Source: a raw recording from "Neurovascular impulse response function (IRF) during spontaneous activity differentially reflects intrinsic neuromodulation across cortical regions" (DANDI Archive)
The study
The authors image the dorsal cortex of awake, head-fixed mice through a wide-field microscope during spontaneous activity, to ask whether the coupling between neuronal activity and blood vessels depends on neuromodulation and arousal, and whether it differs across cortical regions.

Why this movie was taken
It is one of many such recordings, not chosen for its content. Female Thy1-jRGECO1a mouse, 203 days old, with a GRAB acetylcholine sensor; no stimulus. One of two imaged hemispheres, front up, midline at left; single cells are not resolved. Panels, left to right, same field: calcium (jRGECO1a dF/F), acetylcholine (GRAB-ACh dF/F), total hemoglobin change (blood volume), deoxyhemoglobin change. Brighter means more, on a separate fixed linear scale per panel. Processed change-from-baseline movies, lightly smoothed, two 10 Hz frames averaged (about 0.2 s per frame), 0 to 37.2 s; scale not recorded. Vessel outlines or dimming in panels 1-2 can be artefacts. Behaviour, not visible: pupil (run median 0.27) about 0.44-0.48 at 3-9 s, smaller rises near 15-18 and 21-22.5 s, at or below 0.24 after about 27 s; whisking (median 0.09) 0.15-0.18 until 7.5 s, then intermittent, highest (0.22) near 20 s.

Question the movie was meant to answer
How do calcium, acetylcholine and hemoglobin signals vary over time and across the cortex, and do they relate to each other and to arousal?

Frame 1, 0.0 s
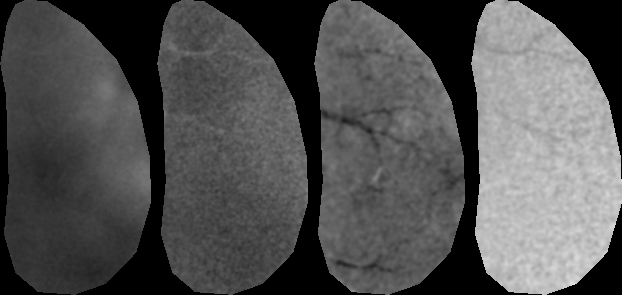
Beneath this window, excitatory projection neurons carry jRGECO1a; Thy1-jRGECO1a lines label layer 5 most strongly, with layers 2/3 and in one line layer 4 (PMC6181368), so the calcium signal pools spiking and dendritic activity from many cells. Basal forebrain axons release acetylcholine across the cortex, and GRAB-ACh reports its extracellular level. Active neurons normally signal to arterioles, directly and through interneurons and astrocytes. The arterioles dilate within about a second, raising total hemoglobin, and the oxygenated inflow then washes out deoxyhemoglobin. Noradrenaline and acetylcholine can also change vessel tone, so the experiment asks whether arousal alters this coupling, and whether it does so differently by region.

At the start the mouse is already whisking above its median. Calcium is uneven: lateral cortex, in an anterolateral patch and along the lateral edge, is more active than medial and posterior cortex, probably including somatosensory territory. Acetylcholine is about 1% below its baseline, slightly higher laterally and lowest posteriorly. The vessels do not mirror the calcium pattern: blood volume is nearly uniform in the tissue, about 1 uM below baseline, and lowest along branching surface vessels, which could mean narrowing or movement. Deoxyhemoglobin is uniform and close to its baseline, so little extra arterial blood has probably arrived, though one frame cannot show whether a dilation is coming.

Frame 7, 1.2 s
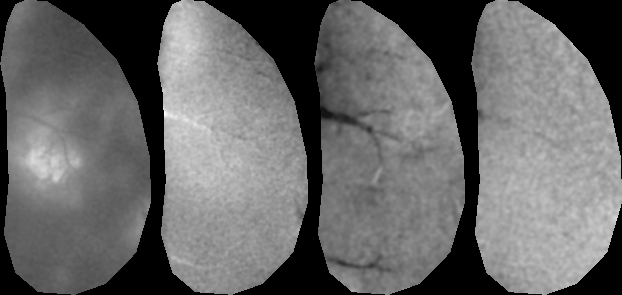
Cortical activity has moved from lateral cortex to a medial focus. The lateral calcium excess fades into a general rise by about 0.4 s, a faint band then links anterolateral and medial cortex, and from 0.8 s a spot in medial mid-cortex grows into an intense, patchy focus. Pyramidal populations there are probably recruited together through recurrent and long-range excitation; hindlimb or trunk sensory cortex is a possible site, perhaps driven by movement.

Acetylcholine rises more broadly: across the cortex mostly by 0.4 s, before the focus stands out, then furthest in anteromedial cortex, which started no higher than the cortical median. This suggests widespread cholinergic drive during arousal, with regional differences in release or clearance.

Blood volume only begins to rise at 1.2 s, across the cortex rather than beneath the focus, as expected if local dilation lags by about a second. Deoxyhemoglobin is modestly lower but has fluctuated. The dark surface vessels change too abruptly for wall constriction; movement is likelier.

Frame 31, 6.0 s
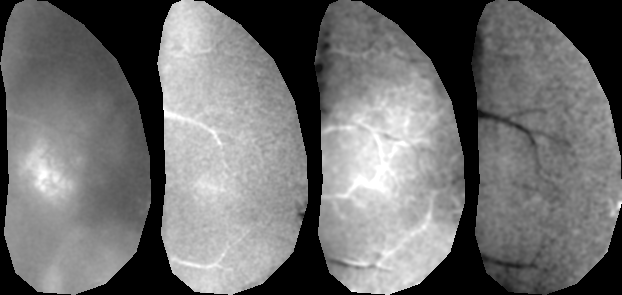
Neurovascular coupling now becomes visible, with blood arriving after activity. The medial focus dims at 1.8-2.0 s, then its pyramidal populations fire again more strongly from 2.2 s, joined by an anterolateral patch near 2.8 s; the focus stays at the top of the display range until about 5 s, so its true peak cannot be timed, and then weakens. Branching surface vessels, probably pial arterioles, gain blood volume from 1.6 s, within about a second of the first focus, and stay filled. Around them blood volume rises cortex-wide in pulses, near 1.8, 3.4 and 5.4 s, with partial troughs at 2.4 and 4.4 s that are too quick to be dilation alone and may include movement. By 5.2-6.0 s the excess is greatest over the focus and reaches anterolateral and posterior cortex, perhaps through dilation conducted along vessel walls as well as wider activity. Anteromedial cortex instead falls to its lowest volume at 4.4 s.

Deoxyhemoglobin drops cortex-wide by 2.0 s, before the larger burst, so that burst cannot explain it; earlier inflow, arousal or movement might. Tissue then partly recovers while the mid-cortical vessel draining medially, probably a vein, stays low, consistent with oxygenated outflow.

Acetylcholine is highest around 2.4-4.8 s, then eases while the pupil remains large. It stays strongest anteromedially, where blood volume rises least, so acetylcholine level alone does not predict inflow.

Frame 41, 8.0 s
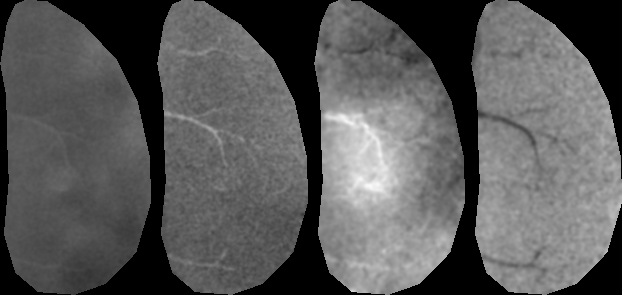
The cortex is leaving its aroused, active state, and its vessels follow late. The medial pyramidal populations keep firing with a last strong burst at 6.8 s, then fall steeply and are quiet by 7.6-7.8 s, probably as excitation wanes and inhibition takes over; a faint lateral patch at 7.4-7.6 s is brief.

Acetylcholine falls cortex-wide, mostly between 6.8 and 7.6 s, with anteromedial cortex losing its excess last. Cholinergic axons probably release less as whisking subsides near 7.5 s, while the still-large pupil lags or follows another arousal signal.

Blood volume over the former focus creeps up to its peak near 7.4 s, while the rest of the cortex holds level. By 8.0 s the excess has retreated from lateral and posterior cortex to a medial core, and the curved vein beside it has filled. That late local peak fits delayed dilation following sustained firing, and its timing against falling acetylcholine argues against moment-to-moment cholinergic control.

Deoxyhemoglobin rises across the tissue even before blood volume peaks, so washout is not simply tracking volume; reduced flow or motion could contribute. The presumed mid-cortical vein stays low, consistent with oxygenated blood still draining.

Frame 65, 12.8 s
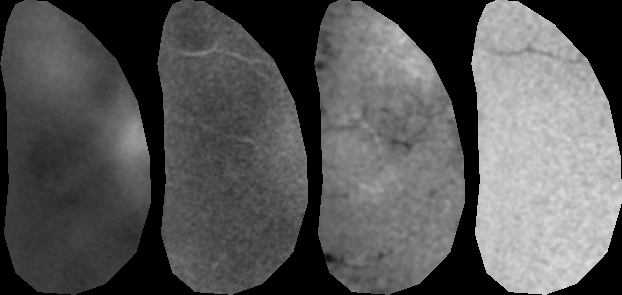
The aroused cortex's blood surge is ending while its activity reorganises laterally and frontally. Blood volume over the former medial focus collapses by 8.8 s and fades further over the next 2 s, probably as arterioles regain tone. Deoxyhemoglobin rises cortex-wide by 8.8 s, stays on a plateau from about 10 to 11.6 s, then eases. The presumed mid-cortical vein loses its low signal and briefly exceeds the tissue, as expected when less oxygenated blood drains.

Pyramidal populations become active posterolaterally at 9.4-9.6 s and anterolaterally at 9.8-10.2 s. The lateral edge then fires in separate bursts from 10.4 s, alternating with an anterolateral burst at 11.2-11.4 s; frontal cortex joins by 12.8 s. Medial cortex stays quiet. Anterolateral blood volume rises from 10.8 s, about a second after its first firing, and peaks by 12.2 s, while a frontal vessel's deoxyhemoglobin drops from 11.2 s. Local coupling thus appears to persist at low acetylcholine, though posterolateral activity brings no equally clear inflow.

Acetylcholine stays about 1.4% below baseline, with anteromedial cortex now among the lowest instead of highest, then recovers slightly by 12.8 s. Cholinergic tone there apparently swings most with arousal, although hemoglobin absorption could distort this signal.

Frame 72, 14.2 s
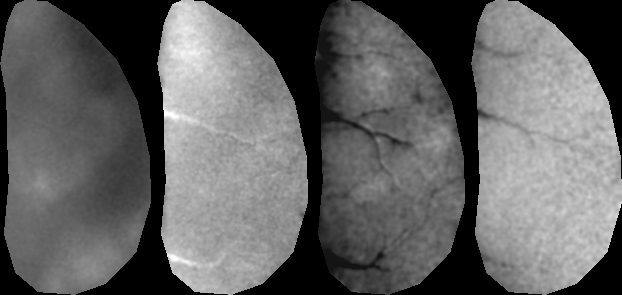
The cortex switches from quiet, lateral activity back toward an aroused state. Pyramidal firing at the lateral edge, strongest at 13.0 s, spreads medially by 13.2-13.4 s alongside a frontal patch, and shrinks by 13.6 s to an oblique band at its medial side, probably a travelling wave of excitation. At 14.0 s calcium then jumps across nearly the whole cortex, frontally and in the old medial focus most clearly, with a posterior patch; by 14.2 s lateral cortex has fallen quiet again while the medial and posterior populations stay active.

Acetylcholine is low until 13.8 s, then surges everywhere at 14.0 s, most anteromedially, and climbs further by 14.2 s. This resembles the opening sequence and supports anteromedial cortex swinging most. Cholinergic axons probably fire with a brief arousal, as whisking rises and ahead of the pupil rise near 15 s, though reduced hemoglobin absorption may inflate the signal.

Lateral blood volume rises by 13.4 s, about a second after the burst that began at 12.6 s, again consistent with local coupling at low acetylcholine. The sudden volume loss along surface vessels and near the midline at 14.0 s is too fast for arteriolar constriction alone; movement is likelier, making the accompanying deoxyhemoglobin dip in the mid-cortical vein uncertain too.

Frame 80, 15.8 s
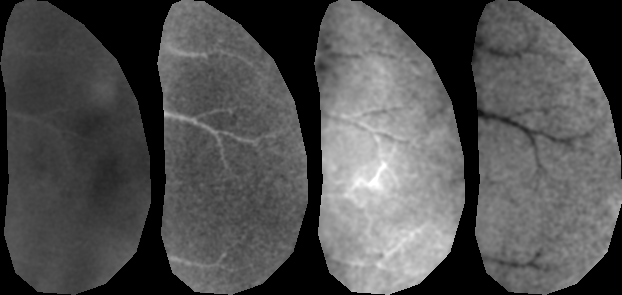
The reactivated cortex now draws in blood, repeating the earlier coupling on a smaller scale. Posterior pyramidal populations brighten posterolaterally at 14.4 s, and the medial focus stays weakly active until about 15.4 s. Both then quieten, leaving a faint anterolateral patch.

Blood volume rises widely by 14.8 s and concentrates in a branching vessel beside the medial focus, peaking near 15.6 s. Posterolateral cortex and its vessel fill too, about a second after activity there. The medial branch has little deoxyhemoglobin counterpart, so it is probably a dilating pial arteriole. Deoxyhemoglobin falls cortex-wide by 15.0 s, then most deeply along the presumed veins, consistent with oxygenated blood reaching the drainage.

Acetylcholine peaks at 14.2-14.4 s, dips at 14.6 s, holds a lower plateau to about 15.4 s, and is near baseline or below by 15.8 s, anteromedial cortex again last, even as the pupil is rising. This suggests a cholinergic pulse of about 1.5 s that ends before the pupil response. Vessel imprints point to hemoglobin contamination, but deoxyhemoglobin is low while acetylcholine falls, which should brighten rather than dim the sensor, so absorption probably does not explain the decline.

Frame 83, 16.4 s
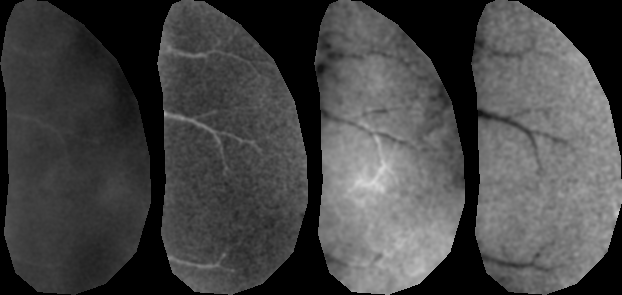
The cortex is quiet again, and its blood surge is draining away. Pyramidal firing stays low: the anterolateral patch flickers and is gone by 16.4 s, leaving a faint lateral patch and a quieter frontal and lateral edge. With little new drive, arterioles probably regain tone. Blood volume falls across the cortex within 0.6 s, reaching its lowest level along the anterolateral and lateral margin, while the old medial focus and posterolateral cortex keep the most excess.

Deoxyhemoglobin climbs across the tissue by 16.4 s, and the veins' finer branches lose their low signal while the main mid-cortical trunk stays low, consistent with inflow slackening before the oxygenated blood has cleared.

Two vessels now lie side by side at the medial focus. The branching vessel that filled first remains full but has little deoxyhemoglobin contrast, as an arteriole should. The neighbouring curved vessel, which carries the clear deoxyhemoglobin signal, gains a little volume later, as a draining vein would. The paired light and dark edges suggest slight movement.

Acetylcholine drops further, although the pupil is still in its rise, supporting a cholinergic pulse briefer than the pupil response.

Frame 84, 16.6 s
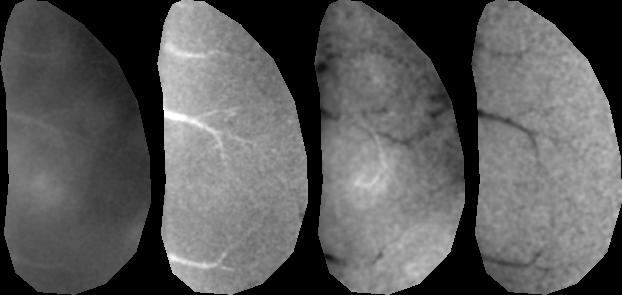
A second cholinergic pulse reaches the cortex as pyramidal populations in the medial focus fire again. Within 0.2 s acetylcholine rises everywhere by about 2.7%, most in anteromedial cortex, and calcium brightens at the old medial focus, in neighbouring posteromedial cortex and weakly along the posterolateral edge. This is the third such pairing, so a shared arousal or movement signal probably drives both; their order is not resolved here.

Tissue deoxyhemoglobin rises slightly during the jump and blood volume barely changes, also over the focus, where it remains high, so reduced hemoglobin absorption is unlikely to explain the pulse. It falls within the pupil's rise, which refines my earlier contrast: one pupil response may span several short cholinergic pulses.

No new inflow is visible yet, as expected given the roughly one-second lag; the medial and posterolateral blood excess is left from the previous surge. Abrupt volume loss along anterolateral and midline vessels again suggests movement, so the fading of the presumed vein's finer branches in deoxyhemoglobin is only weak evidence of clearance.

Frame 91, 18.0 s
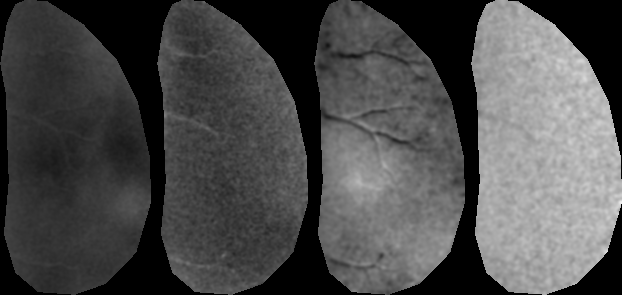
The brief arousal subsides and the cortex empties of its extra blood. Pyramidal populations in the medial focus fire hardest at 16.8 s, fall quiet by 17.2 s, and drop below their surroundings by 18.0 s, perhaps through inhibition or adaptation. By then a lateral-to-posterolateral patch is active, the same lateral shift that followed the first arousal.

Acetylcholine falls sharply by 16.8 s, then more slowly. Anteromedial cortex holds its excess last, but is among the lowest regions by 17.6-18.0 s. The first drop, in 0.2 s, is probably too fast for this sensor and coincides with loss of bright vessel imprints and a deoxyhemoglobin rise, so movement or hemoglobin probably shaped part of the 16.6 s pulse.

Medial blood volume continues the decline it began at 15.6 s; a small rise at 16.8 s is shared by the whole cortex, and no clear second local surge follows, so the burst may have been too short. Deoxyhemoglobin rises cortex-wide and venous contrast nearly vanishes by 18.0 s, consistent with the oxygenated blood having drained. Frontal and mid-cortical surface vessels lose volume, though their paired edges suggest some movement.

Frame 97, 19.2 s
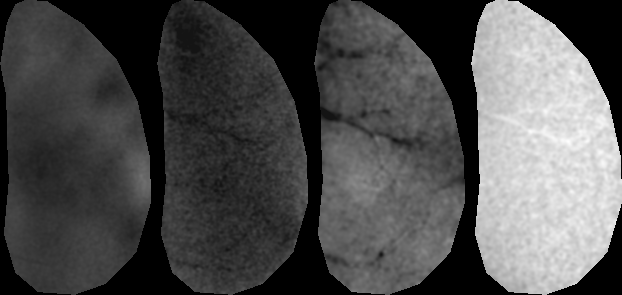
The cortex settles into a low-arousal state, with less oxygenated blood now in its drainage. The lateral pyramidal patch shifts medially and fades by 18.4 s. Lateral and mid-cortical firing then sinks to its low by 18.8 s, before calcium returns broadly at 19.2 s, strongest along the lateral edge. This silence followed by widespread recruitment resembles the slow fluctuations of quiet wakefulness, probably a shared drop and return of excitation.

Acetylcholine declines further, lowest in anteromedial cortex, so the late rebound does not need a cholinergic pulse. Its vessel imprints turn from bright to dark by 19.2 s, so its exact depth is uncertain.

The medial blood excess shrinks, consistent with arterioles regaining tone. Deoxyhemoglobin climbs across the tissue first; the mid-cortical vessel then exceeds it from 18.8 s, peaking at 19.0 s. This repeats the aftermath of the first surge and strengthens its identification as a vein. Inflow to the new lateral activity is not yet visible.

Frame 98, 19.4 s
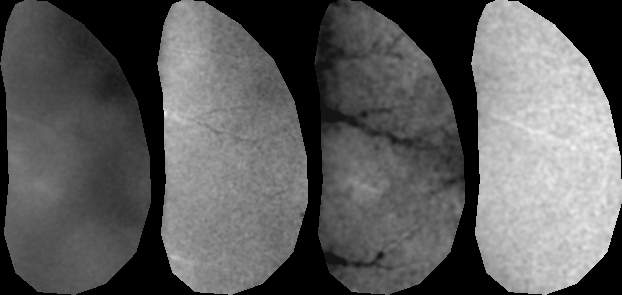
Arousal interrupts the quiet state: acetylcholine surges across the cortex within 0.2 s, by nearly 3%, and pyramidal activity shifts from lateral to medial cortex. Anteromedial cortex goes from the lowest acetylcholine to the highest, as at 14.0 s, probably because basal forebrain axons fire together. Whisking peaks near 20 s and the pupil rises from about 21 s, so this surge probably begins before both peak.

The lateral-edge calcium patch vanishes and anterolateral cortex becomes quietest, while the old medial focus brightens weakly. The broad recruitment at 19.2 s was therefore short-lived laterally. State-dependent inhibition or withdrawn input could silence those populations; the frames cannot separate these.

Surface vessels, especially near the midline, lose blood volume too abruptly for constriction alone. Movement is likely, and brightening of the acetylcholine signal near those vessels could inflate the surge locally, but tissue hemoglobin changes too little to account for most of it. Deoxyhemoglobin dips slightly, but the presumed vein still exceeds the tissue, so fresh oxygenated blood has not visibly reached it.

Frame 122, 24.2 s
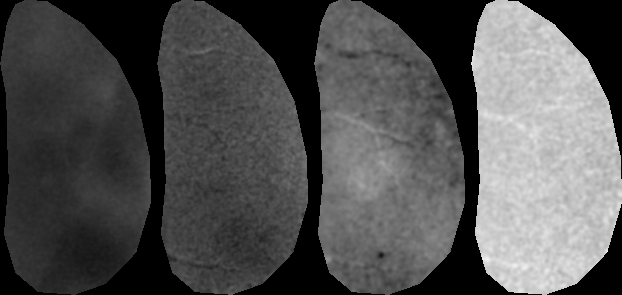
A full arousal response runs its course, again leaving extra blood where activity was strongest. Pyramidal populations in medial and anterolateral cortex are recruited by 20.2 s, narrowing to a small medial spot at 21.0 s that is far weaker than the first focus. It has faded by 22.0 s; a lateral-to-posterolateral patch follows at 22.6 s without clear inflow.

Blood volume over the medial focus rises from 20.0 s, peaks at 20.6 s and keeps a smaller excess to 22.6 s as its branching arteriole stays full, outlasting the calcium. Deoxyhemoglobin falls first in tissue, then most deeply in the presumed veins at 21.0 s, the order expected as oxygenated blood passes into drainage. It rebounds above its starting level by 23.4 s, peaks at 23.6 s with the vein above tissue, probably because flow slackens, and is falling again by 24.2 s.

Acetylcholine climbs to its high at 20.8-21.2 s, strongest anteromedially, and most of the rise is lost by 22.0 s while the pupil is still enlarged; it therefore follows whisking more closely. Bright venous imprints suggest hemoglobin inflates its peak. A smaller surge at 23.4 s, cortex-wide but greatest anteromedially, accompanies weak medial calcium, but both are gone by 24.2 s.

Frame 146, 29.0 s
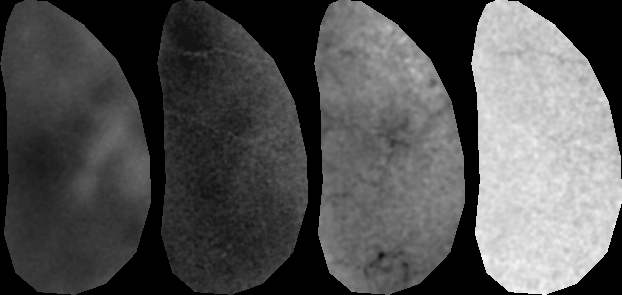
The cortex passes through one last small arousal, then sinks into its lowest-acetylcholine state so far, where lateral and frontal activity dominates. Acetylcholine rises from 24.6 to 24.8 s, most anteromedially, as medial, anterolateral and lateral pyramidal populations fire weakly. Oxygenated blood arrives at the same time: deoxyhemoglobin has fallen about 3 uM since 23.6 s, reaching a trough at 24.6 s, and blood volume peaks cortex-wide at 25.0 s. This inflow probably answers the 23.4 s activity or arousal itself. The vessel that then fills beside the focus follows the curved course of the presumed vein, so it is probably drainage, distinct from the arteriole that filled in earlier surges.

Acetylcholine then falls, deepest anteromedially, as the pupil constricts; high deoxyhemoglobin may deepen this reading. Pyramidal firing strengthens at the lateral edge by 25.4 s and frontally by 26.6 s. After a near-silent instant across the cortex at 27.6 s, anterolateral cortex fires at 28.0-28.6 s while lateral cortex behind falls silent; oblique bands reactivate there by 29.0 s. These large swings suggest synchronised, quiet-state dynamics.

Deoxyhemoglobin peaks near 26.6-27.4 s, probably with reduced inflow, then eases. Anterolateral volume rises by 28.8-29.0 s as the frontal vessel's deoxyhemoglobin drops, again consistent with local coupling without high acetylcholine. A faint anterolateral acetylcholine patch at 28.2-28.4 s overlaps the calcium peak; optical crosstalk, reported at about 3-9% of the green signal in a similar system (PMC11177117), could contribute but looks too small to explain it all.

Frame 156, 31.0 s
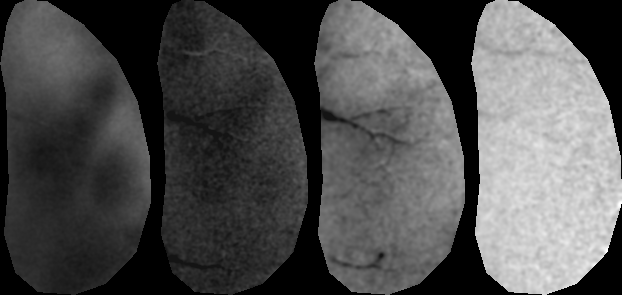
The cortex stays in its low-arousal state, with pyramidal populations switching on and off within a few tenths of a second. Lateral-edge firing peaks at 29.6 s, then collapses by 30.0 s as anterolateral cortex reaches its own trough. Frontal activity spreads, and an oblique lateral band reappears at 30.6 s, becoming strongest anterolaterally by 31.0 s. Shared synaptic excitation and inhibition probably produce these alternations.

Acetylcholine rises modestly at 30.0 s, then falls again by 30.6 s, with the pupil small, so any cholinergic pulse is weak. Its anterolateral gap matches the calcium trough, which could reflect some optical crosstalk or locally reduced release; the frames cannot separate these.

Frontal blood volume steps up at 30.4 s, about a second after frontal firing strengthened. The lateral edge gains volume too: its excess over the rest of the cortex grows from 29.4 s to a maximum near 30.4 s, within about a second of the lateral burst. Both are again consistent with local coupling without strong acetylcholine. Deoxyhemoglobin eases slightly by 31.0 s. Sharp dark vessels shared by blood volume and acetylcholine then suggest movement, not constriction.

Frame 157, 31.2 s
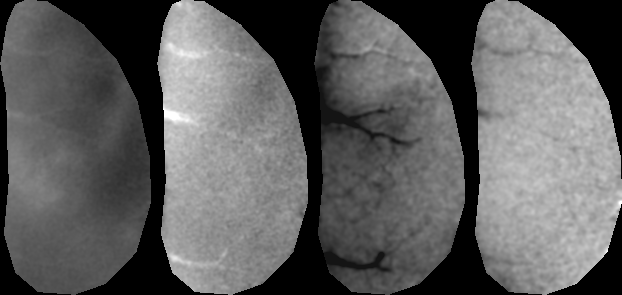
Another arousal-like switch interrupts the quiet state. Within 0.2 s acetylcholine surges across the cortex by about 3.7%, most in anteromedial cortex, while the frontal and oblique lateral populations lose their sharp outlines, the lateral edge falls silent, and the medial focus and adjoining posteromedial cortex become active. This is the pairing seen at 14.0 and 19.4 s, probably reflecting a common arousal or movement signal. The pupil stays small, however, so a cholinergic surge need not bring a large pupil response.

The surge's size is uncertain: surface vessels leading to the midline turn bright in the acetylcholine signal as they and the medial tissue abruptly lose blood volume, so reduced absorption or movement probably inflates it. The rise is smallest at the lateral edge and also small anterolaterally, both with low calcium; anteromedially it is more than twice as large, too big a difference for crosstalk alone, which leaves room for a real medial-to-lateral gradient in release.

Deoxyhemoglobin falls together with total volume, which fits displaced blood or movement better than fresh inflow. Any vascular response to the medial firing is still to come.

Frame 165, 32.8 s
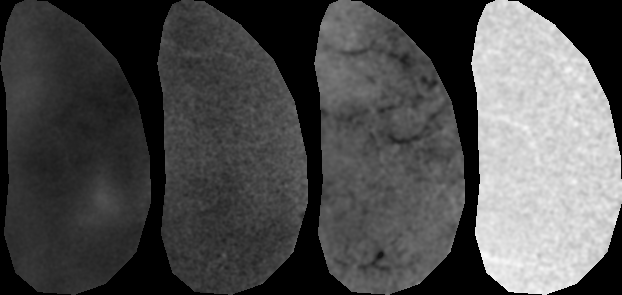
The arousal-like switch collapses almost at once, and the cortex returns to patchy, low-acetylcholine activity. Pyramidal firing in the medial focus fades by 31.4 s. Separate posterolateral, anterolateral and lateral populations then light up at 31.8-32.0 s, joined by a frontal patch near the midline. Mid-cortex falls quiet by 32.6 s, before one lateral-to-posterior spot fires at 32.8 s, probably through local recurrent excitation.

Acetylcholine drops steeply by 31.8 s, anteromedial cortex last, then reaches a low. The mid-cortical vessel's imprint flips from bright to dark as it refills with less oxygenated blood, so hemoglobin or movement inflated part of the surge. A posterolateral acetylcholine patch overlaps calcium at 31.8-32.0 s; local release or some crosstalk could explain it.

Blood volume refills cortex-wide, most of all frontally, peaking at 31.8 s. The former focus also rises by then, and over about a second it climbs from clearly below the cortical median to level with it, so inflow there is at most weak. The vessels' refilling accompanies rising deoxyhemoglobin, which suggests that much of it is returning venous blood; volume then declines, although frontal tissue keeps a slight excess. By 32.8 s deoxyhemoglobin is high throughout, with the presumed vein above tissue, consistent with weak perfusion.

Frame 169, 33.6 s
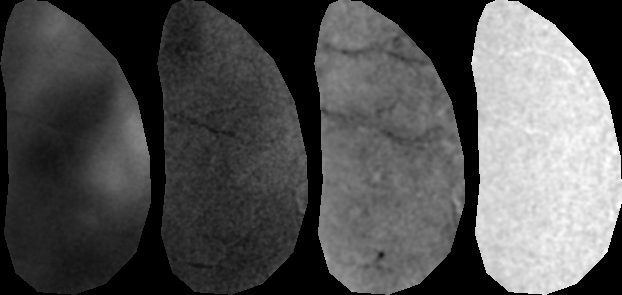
The cortex sinks further into its low-acetylcholine state, and its pyramidal populations fire in turn rather than together. The lateral-to-posterior spot fades by 33.2 s as an anterolateral patch lights up and a belt across mid-cortex falls silent. By 33.4 s the anterolateral patch is gone and lateral cortex fires, strengthening along its edge by 33.6 s with frontal cortex, while an oblique silent band separates them. Alternating synaptic excitation and inhibition probably drive these switches, since acetylcholine shows no pulse.

Acetylcholine falls most anteromedially, again the region of largest swing. Its slightly higher patches follow calcium, anterolaterally at 33.2 s and laterally by 33.6 s. Optical crosstalk probably contributes, but the patches are larger than the 3-9% reported for a similar system (PMC11177117), so local release remains possible.

Deoxyhemoglobin stands out in the presumed mid-cortical and frontal veins at 33.2-33.4 s, then their contrast weakens. Tissue blood volume edges up broadly, without matching any active patch; slightly better-oxygenated outflow may be beginning. Inflow to the new lateral firing is not yet due.

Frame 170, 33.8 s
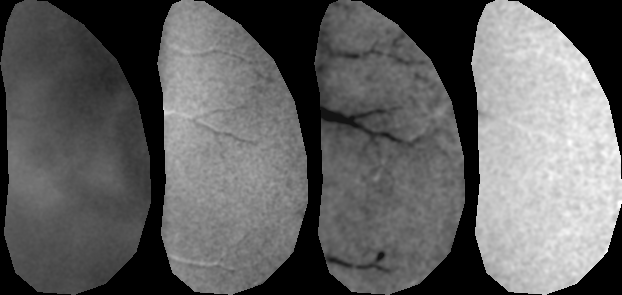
The low-arousal cortex switches again within 0.2 s: acetylcholine jumps everywhere, with anteromedial cortex going from lowest to among the highest, while pyramidal firing along the lateral edge collapses. The medial focus becomes weakly active, a smaller lateral patch persists inside the edge, and anterolateral cortex falls quietest. A shared burst of arousal or movement probably drives this recurring pattern, although the pupil remains small.

The cholinergic rise is much weaker at the quiet lateral edge and anterolaterally than medially. Anterolateral calcium does not fall, so crosstalk cannot explain the small rise there, which favours a genuine medial-to-lateral gradient in release.

The midline-directed vessels abruptly lose blood volume, most deeply in the mid-cortical trunk, whose midline end turns bright in the acetylcholine signal while its branches stay dark. Reduced hemoglobin absorption may therefore inflate the surge near the midline, while paired light and dark edges along its branches indicate movement. A brief pressure change squeezing veins near the midline is possible, but unproven. Deoxyhemoglobin dips slightly, mostly medially, alongside falling volume, so this is not fresh inflow. Any response to the lateral or medial firing is not yet due.

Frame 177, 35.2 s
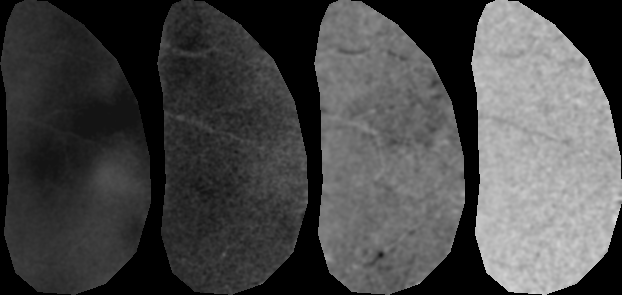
The brief arousal fades, and the cortex returns to patchy firing while better-oxygenated blood appears to arrive. Pyramidal populations in the medial focus weaken by 34.0 s. An anterolateral patch peaks at 34.4 s, then falls silent as lateral cortex takes over; by 35.2 s a lateral patch fires beside silent anterolateral and medial cortex, probably through shifting excitation and inhibition.

Acetylcholine falls steeply, frontal anteromedial cortex last, then reaches its low there. Its decline continues while deoxyhemoglobin drops, which should brighten the sensor, so this later fall is probably real. The lateral excess extends beside silent anterolateral cortex, so crosstalk alone cannot explain it.

Midline-directed vessels refill by 34.2 s with deoxyhemoglobin high, suggesting returning venous blood. Blood volume then peaks across the cortex at 34.4 s, highest along the lateral edge, which fired most strongly at 33.6 s, and frontally. Deoxyhemoglobin falls cortex-wide by 34.8 s, and the presumed vein drops below tissue by 35.2 s as volume declines again, fastest anterolaterally. The sequence is consistent with delayed inflow after the lateral burst and the arousal, though its breadth argues against a purely local response.

